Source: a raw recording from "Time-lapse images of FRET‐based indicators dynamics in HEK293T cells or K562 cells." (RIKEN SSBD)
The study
The authors test FRET-based indicators of binding between clustered protocadherins, cell-surface adhesion proteins, on neighbouring cells. Two separately transfected live human HEK293T populations were mixed and imaged 24 h later by confocal microscopy (60x). Original and optimized linkers, and matched and mismatched protocadherin pairs, are compared.

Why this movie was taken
It is one of several close-ups of single donor-acceptor contacts, here a matched pair with optimized linkers. Both cells express mouse γB2 with EC2-EC3 from γA3, lacking the intracellular domain; one carries the donor mTurquoise2 in EC1, the other the acceptor Venus in EC5. Top, cyan: donor (405 nm excitation). Bottom, yellow: acceptor excited directly at 515 nm, not a FRET channel. Both panels show the same 27.6 x 7.2 µm field, 0.046 µm per pixel. 60 frames, about 1.05 s apart, 0 to 62.2 s. Between frame 10 (9.8 s) and frame 11 (11.0 s), a full-power 515 nm pulse was aimed at a 2.8 µm circle (not drawn), about 20% from the left and 38% from the top of each panel, to bleach Venus. In this assay, donor brightening there would indicate FRET. One plane, lightly smoothed, fixed contrast per channel, no drift or fading correction; the brightest donor pixels saturate. Temperature unknown.

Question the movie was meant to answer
Does donor or acceptor signal at the contact change after the pulse, where, and how does it behave over the following minute?

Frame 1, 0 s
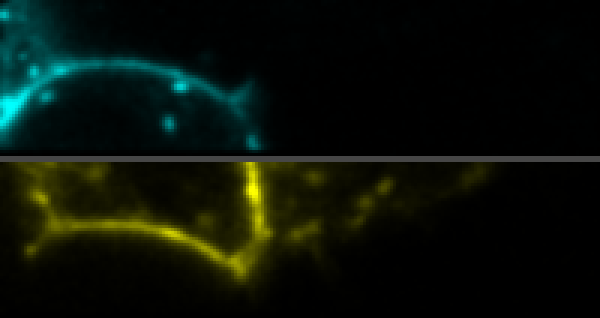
Two HEK293T cells meet along a curved junction, each presenting the same protocadherin. In other work, clustered protocadherins bind across the gap as antiparallel dimers, EC1 facing EC4 and EC2 facing EC3, with EC2-EC3 largely setting who matches whom. That geometry should bring mTurquoise2 in one cell's EC1 near Venus in the partner's EC5, letting Venus quench the donor by FRET. Without the intracellular domain, adhesion is tested largely apart from cytoplasmic signalling, and such truncations often reach the surface better. Destroying Venus will ask whether the donor is released from quenching.

Now, before the pulse, the contact is already established: donor and Venus follow the same arc, donor cell below and acceptor cell above. This overlap is compatible with binding but cannot prove it, since light microscopy does not resolve the intercellular gap. The planned bleach spot covers the arc's crest, leaving its flanks as references.

The donor cell also holds bright puncta inside the arc without clear Venus counterparts, probably trafficking vesicles carrying its own protein. Venus is brightest on a border leaving the junction's far end, where donor is largely absent, perhaps a contact between two acceptor cells. The donor-rich membrane at the opposite end is near saturation, so brightening there could be missed.

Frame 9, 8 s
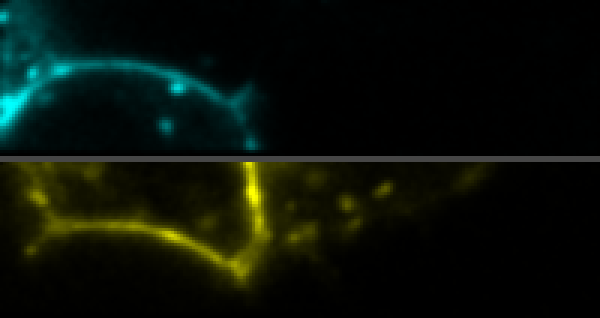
The junction holds steady before the pulse: mTurquoise2 and Venus keep the same arc, the donor's brightness at the crest varying by only about 1% while Venus fades by about 5% under routine imaging. A Venus-rich patch just past the crest, toward the far corner, also stays in place for 8 s. This fits protocadherins held in a slowly remodelling adhesive assembly, but a steady pattern could hide molecules exchanging within it; any Venus return after bleaching will test that. Against so quiet a donor baseline, even a small abrupt change at the crest after the pulse would stand out.

Compartments inside the cells are more mobile. Beyond the bright Venus border, an elongated Venus structure resolves into two puncta by about 3 s, one shifting less than a micrometre, probably vesicles separating. In the donor cell, one punctum beneath the near end of the arc fades sharply between about 5 and 7 s, probably leaving the focal plane, while others creep only slightly. Vesicles drifting near the arc could therefore mimic local donor changes.

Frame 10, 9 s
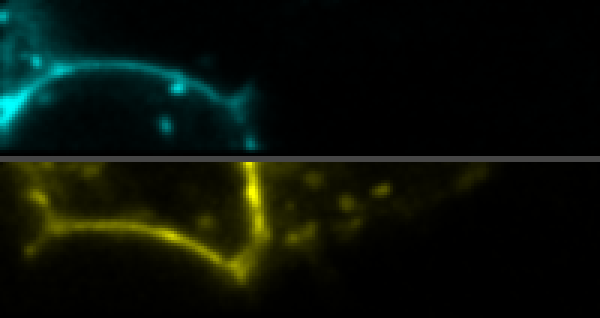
The junction remains steady just before the pulse: mTurquoise2 and Venus keep their shared arc, with no clear change at the crest. The donor baseline for the FRET test is therefore stable.

Membrane traffic beside the junction is faster than its anchored proteins. A donor punctum just outside the arc's near end shifts roughly 0.6 µm away from the arc in about 1 s. If it is the same vesicle in both frames, this speed is compatible with motor-driven transport, though one step cannot rule out passive motion or a different vesicle entering focus. Its position amid hazy donor signal beyond the arc suggests a second donor-expressing cell there, so the near-saturated membrane may be a donor-donor contact. The donor-rich patch on the arc's near shoulder dims slightly, but this is close to ordinary flicker and lies outside the planned bleach spot.

In the acceptor cell, a Venus punctum above the far flank becomes clearer, probably a vesicle moving into focus.

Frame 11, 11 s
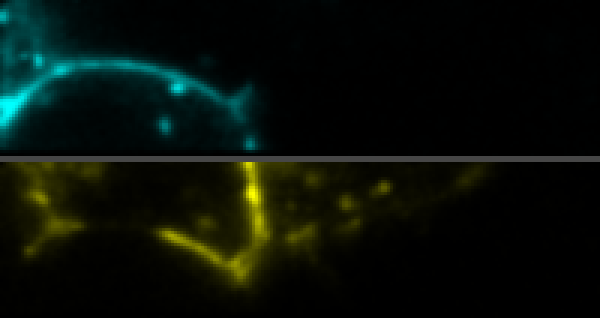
The pulse has destroyed about 90% of Venus fluorescence at the arc's crest, leaving a gap about 3.5 µm long, slightly wider than the targeted circle. The protein and junction need not have gone anywhere: mTurquoise2 still traces an unbroken membrane through the gap. Venus haze in the acceptor cell just above the crest falls to about a fifth, as expected from light reaching that cell's nearby membrane or cytoplasm.

Along that stretch, the donor jumps by about 24%, far beyond its 1% flicker before the pulse, while the far flank gains only a few percent. The gain is largest where Venus loss is greatest and tapers off toward both bleach edges. This is the pattern expected if paired protocadherins had let Venus quench mTurquoise2, and would correspond to an apparent FRET efficiency near 20%. Photoconverted Venus, or cyan proteins activated directly by yellow-excitation light (10 to 15% in other work on CFP and Cerulean, PMC3072413), could also contribute.

Venus on both flanks remains bright beyond fairly sharp bleach edges, although the crest side of the rich patch has been partly bleached. Unbleached protein has therefore not visibly refilled the crest, though this first view comes too soon to judge exchange.

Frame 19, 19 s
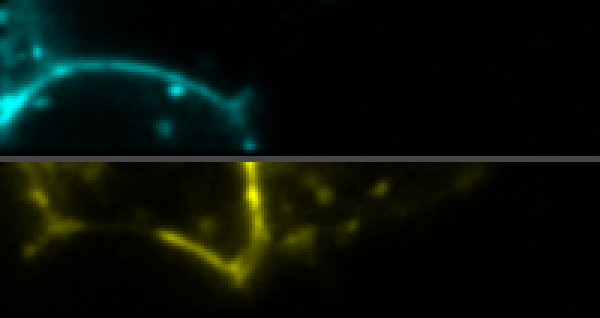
The bleached stretch of junction is not being resupplied: eight seconds on, the Venus gap is still about 3.5 µm long, crossed only by a faint line at roughly 9% of the original contact signal, and its far edge is as sharp as before. A freely diffusing membrane protein, at a typical 0.1 µm²/s, should have blurred those edges by roughly a micrometre. Most acceptor protocadherin therefore seems held in place, probably by trans pairing combined with cis assembly into a zipper-like lattice, as described in other work (PMC8901172). Lacking its intracellular domain, it is unlikely to be held by direct cytoplasmic anchoring through that domain.

The acceptor cell's interior behaves differently. Venus haze just above the crest, cut to about a fifth by the pulse, has already risen to about a third, so some protein away from the contact, in internal membranes or out-of-focus surface, probably exchanges within seconds.

Along the crest, mTurquoise2 keeps its gain of about 24% without decline. This persistence rules out flicker and favours dequenching, although lasting Venus photoproduct remains possible.

Vesicles keep moving: beyond the Venus-rich border, one punctum travels about 1 µm toward it. In the donor cell, a faint punctum reappears beneath the arc's near end, supporting the earlier focus explanation if it is the same one.

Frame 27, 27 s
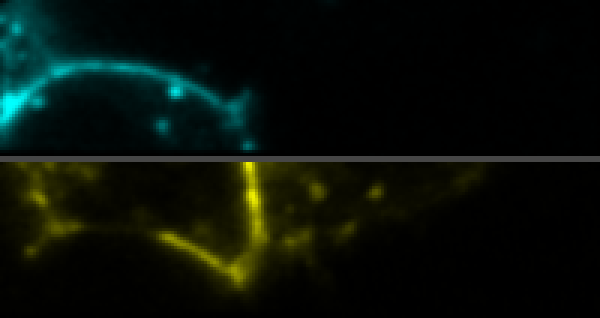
The acceptor protocadherin stays locked in the junction. Sixteen seconds after the pulse, the Venus gap is still about 3.5 µm long and its far-flank edge remains sharp. Free diffusion at 0.1 µm²/s would by now have spread acceptor protocadherin nearly 2 µm inward from each side, filling much of the gap, so the case for most of it being trapped in an adhesive assembly is stronger. With no visible acceptor return to requench it, mTurquoise2 along the crest should stay bright. It does, still about a quarter above its level before the pulse, which suits dequenching but does not exclude a lasting Venus photoproduct.

In the probable second donor cell, a vesicle carrying mTurquoise2 moves away from the junction by about 1.4 µm. It creeps at first, speeds up from about 22 s, covers roughly 0.7 µm in two seconds around 26 s, then slows. This pause-and-run pattern makes motor-driven transport more likely. Two Venus puncta beyond the bright border shift only 0.3 to 0.5 µm toward it, and the faint one above the far flank fades, probably by leaving focus.

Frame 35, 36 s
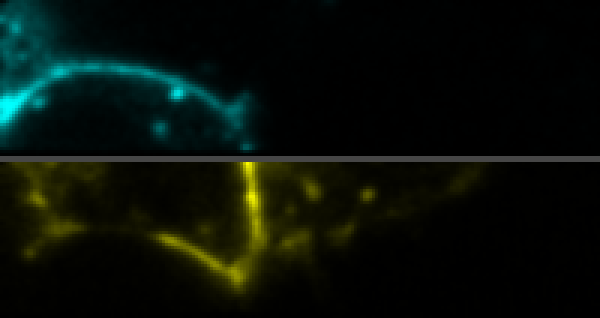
The acceptor protocadherin remains largely trapped. Twenty-five seconds after the pulse, a dark Venus gap still about 3.5 µm long separates the flanks, and its far edge has not blurred. The near edge may have softened by about 0.2 µm. If real, that could be slow exchange at the margin of the adhesive assembly, though the weak, uneven signal there makes it uncertain. Free diffusion at 0.1 µm²/s would have moved protein about 2 µm from each side, so any mobile fraction here is small or much slower.

In the donor cell, mTurquoise2 along the crest holds its gain of about a quarter when followed along the slowly moving arc. It shows no requenching, as expected while Venus has not returned.

Traffic is slower now. The vesicle that ran through the probable second donor cell stays nearly still, while a Venus punctum beyond the bright border wavers back and forth and ends only about 0.4 µm closer to it, consistent with tethered or confined vesicles.

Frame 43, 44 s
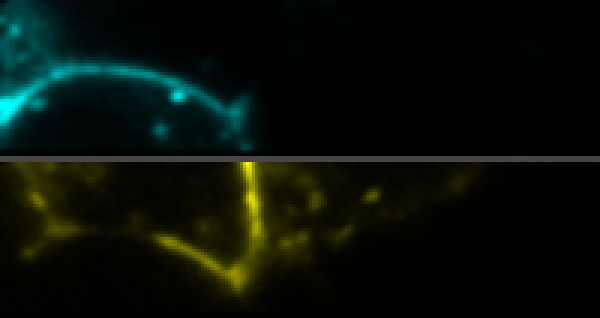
The adhesive junction is still barely exchanging acceptor protocadherin. Thirty-three seconds after the pulse, a gap of about 3.5 µm remains in Venus, crossed only by a faint line, and the slight softening of its near edge has not clearly progressed. The bleached molecules probably still occupy their places in the assembly, blocking visible replacement by fluorescent neighbours. mTurquoise2 remains continuous and steady along the crest, as expected if the donor's partners still lack a working acceptor, though this plateau cannot separate dequenching from a stable Venus photoproduct.

Membrane compartments keep rearranging. Beyond the Venus-rich border, one punctum travels about 0.6 µm roughly parallel to that border, while a fainter spot becomes distinct behind it from about 37 s; they may be separating vesicles, or a second one may be entering focus. In the donor cell, a faint punctum becomes clearer near the junction's far corner from about 40 s, probably a vesicle coming into focus.

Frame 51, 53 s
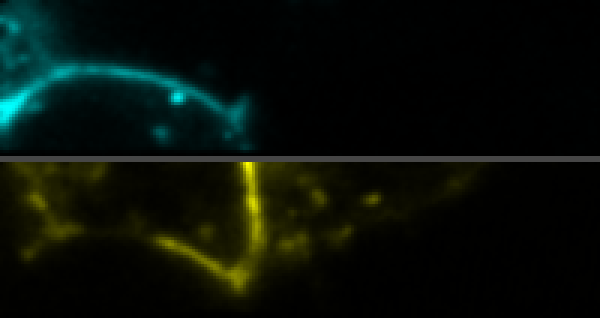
The acceptor protocadherin still is not refilling the crest. Forty-two seconds after the pulse, the Venus gap remains about 3.5 µm long and its flank edges are as sharp as at 44 s. If the edges have spread by less than about 0.4 µm, most of the protein diffuses at no more than roughly 0.002 µm²/s, about fifty times slower than the free value assumed earlier. No Venus vesicle visibly delivers new protein to the crest either. mTurquoise2 there stays continuous and about 30% above its level before the pulse, so the donor shows no sign of requenching.

Vesicles make only small moves. In the donor cell, the punctum beneath the arc's near end merges into the membrane haze by 53 s, through defocus, approach or fusion. In the acceptor cell, the punctum above the far flank becomes clearer again, favouring movement through focus if it is the same one.

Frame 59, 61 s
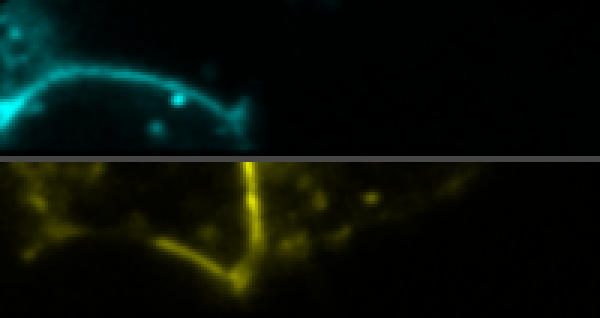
The acceptor protocadherin remains locked in place as the record nears its end. Fifty seconds after the pulse, the Venus gap is still about 3.5 µm long, crossed by the same faint line at about 8% of the original contact signal, and its far-flank edge is no more blurred. Acceptor protocadherin that is neither exchanging laterally nor being delivered in bulk suits a long-lived adhesive assembly.

mTurquoise2 stays continuous along the crest with no decline, its last few percent of upward drift being shared by the unbleached far flank over the minute. A single abrupt rise that then holds is what lasting dequenching predicts when no working acceptor returns. A stable Venus photoproduct would look alike within this contact, so the mismatched pair, with similar Venus loss at its contact, is the decisive control.

In the donor cell, a deep vesicle creeps only about 0.3 µm toward the junction, probably confined. The punctum beneath the arc's near end persists as a small bump on the membrane, so complete fusion looks unlikely. The acceptor punctum above the far flank varies slightly in sharpness, fitting small focus changes.

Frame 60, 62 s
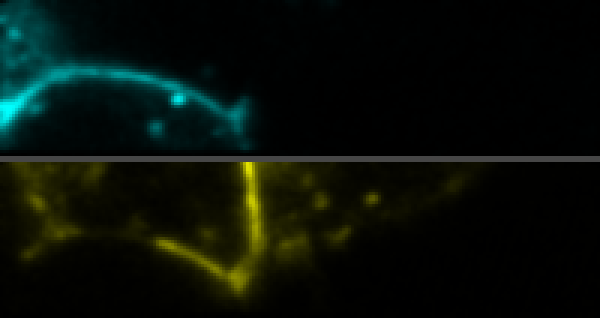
The junction does not visibly change in this last second. The acceptor protocadherin still leaves the crest dark, with the gap about 3.5 µm long and its far-flank edge sharp. mTurquoise2 runs unbroken through that stretch, and its slightly patchier look is within ordinary frame-to-frame flicker, so it is not evidence of requenching.

Over the 51 s since the pulse, then, Venus was lost locally with almost no recovery at the contact, while the donor rose abruptly by about a quarter and held. In two recordings of a mismatched pair, a similar Venus loss raises the donor by no more than about 3%, so photoproduct alone is an unlikely cause. The result fits matched protocadherins bound across the contact and turning over slowly. The immobility shown is the acceptor's alone: donor protein was not bleached, so its exchange is untested, although pairing would probably slow it too.

The donor cell's bump beneath the arc's near end and its deeper vesicle stay put, and the Venus puncta beyond the bright border barely shift.

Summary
Two HEK293T cells present the same protocadherin along a shared arc. In other work, these proteins pair antiparallel across the contact and assemble into zipper-like lattices (PMC8901172), which should bring donor EC1 near acceptor EC5. Before the pulse (0 to 9.8 s), mTurquoise2 and Venus keep the same arc. By 11 s the pulse has removed about 90% of Venus from about 3.5 µm of the crest, while mTurquoise2 remains continuous there and jumps by about 24%. Through 27, 53 and 62 s the Venus gap stays about 3.5 µm long, with almost no refilling of the contact, and the donor gain does not reverse. Most acceptor therefore seems trapped, probably by trans pairing and cis assembly, without direct anchoring through its missing intracellular domain.

The junction is not rigid, however. By 62 s the crest and far flank have shifted roughly 0.4 to 0.6 µm toward the donor cell, with donor and Venus moving together. Vesicles move more freely, some by more than 1 µm.

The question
Both signals change at the crest. Venus falls abruptly to about a tenth between the frames before the pulse and 11 s, and stays low through 27, 53 and 62 s; without local background, the contact only goes from about 7% to 8 or 9% of its original signal. mTurquoise2 rises by about 24% along the same stretch at 11 s, against about 1% flicker, and holds at 24 to 35% to the end when the moving arc is followed. The gain mirrors the Venus loss along the arc; the far flank rises only about 4% at the pulse and about 8% by the end.

The movie answers clearly for both signals. The donor's timing, place and persistence suit FRET dequenching, with an apparent efficiency near 20%. Venus photoproduct could mimic it within one contact, but in two mismatched recordings a similar Venus loss raises the donor by no more than about 3%, whereas a second matched contact rises by about 19%. This small comparison makes specific trans pairing the best explanation.

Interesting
1. The arc bows toward the donor cell while both proteins stay aligned, and the near end moves less than the far flank. Structures left of the near end shift only about 0.1 µm, so uniform stage drift is unlikely, while the Venus border and some vesicles beyond it shift the same way by 0.2 to 0.5 µm. The donor cell may be retracting, or the acceptor cells pushing, with adhesion intact. Confidence is moderate, since focus change could contribute. Inhibiting myosin would test this.

2. Venus haze in the acceptor cell just above the crest falls to about 20% and regains about 40%, much of it within the first 10 s, while the contact beside it stays dark. Acceptor away from the junction, in internal membranes or out-of-focus surface, may exchange freely while paired acceptor does not. Confidence is moderate for the contrast and low for the compartment. Bleaching free surface and contact separately, and bleaching the donor for its exchange, would test this.

3. A bright donor punctum just beneath the far flank stays close to the junction and shifts with it, without a clear Venus counterpart. It may be a docked vesicle of the donor cell's own protein, rather than an internalised trans pair. Confidence is moderate for tethering and low for identity. Endosomal and secretory markers, or surface labelling of each cell, would test this.

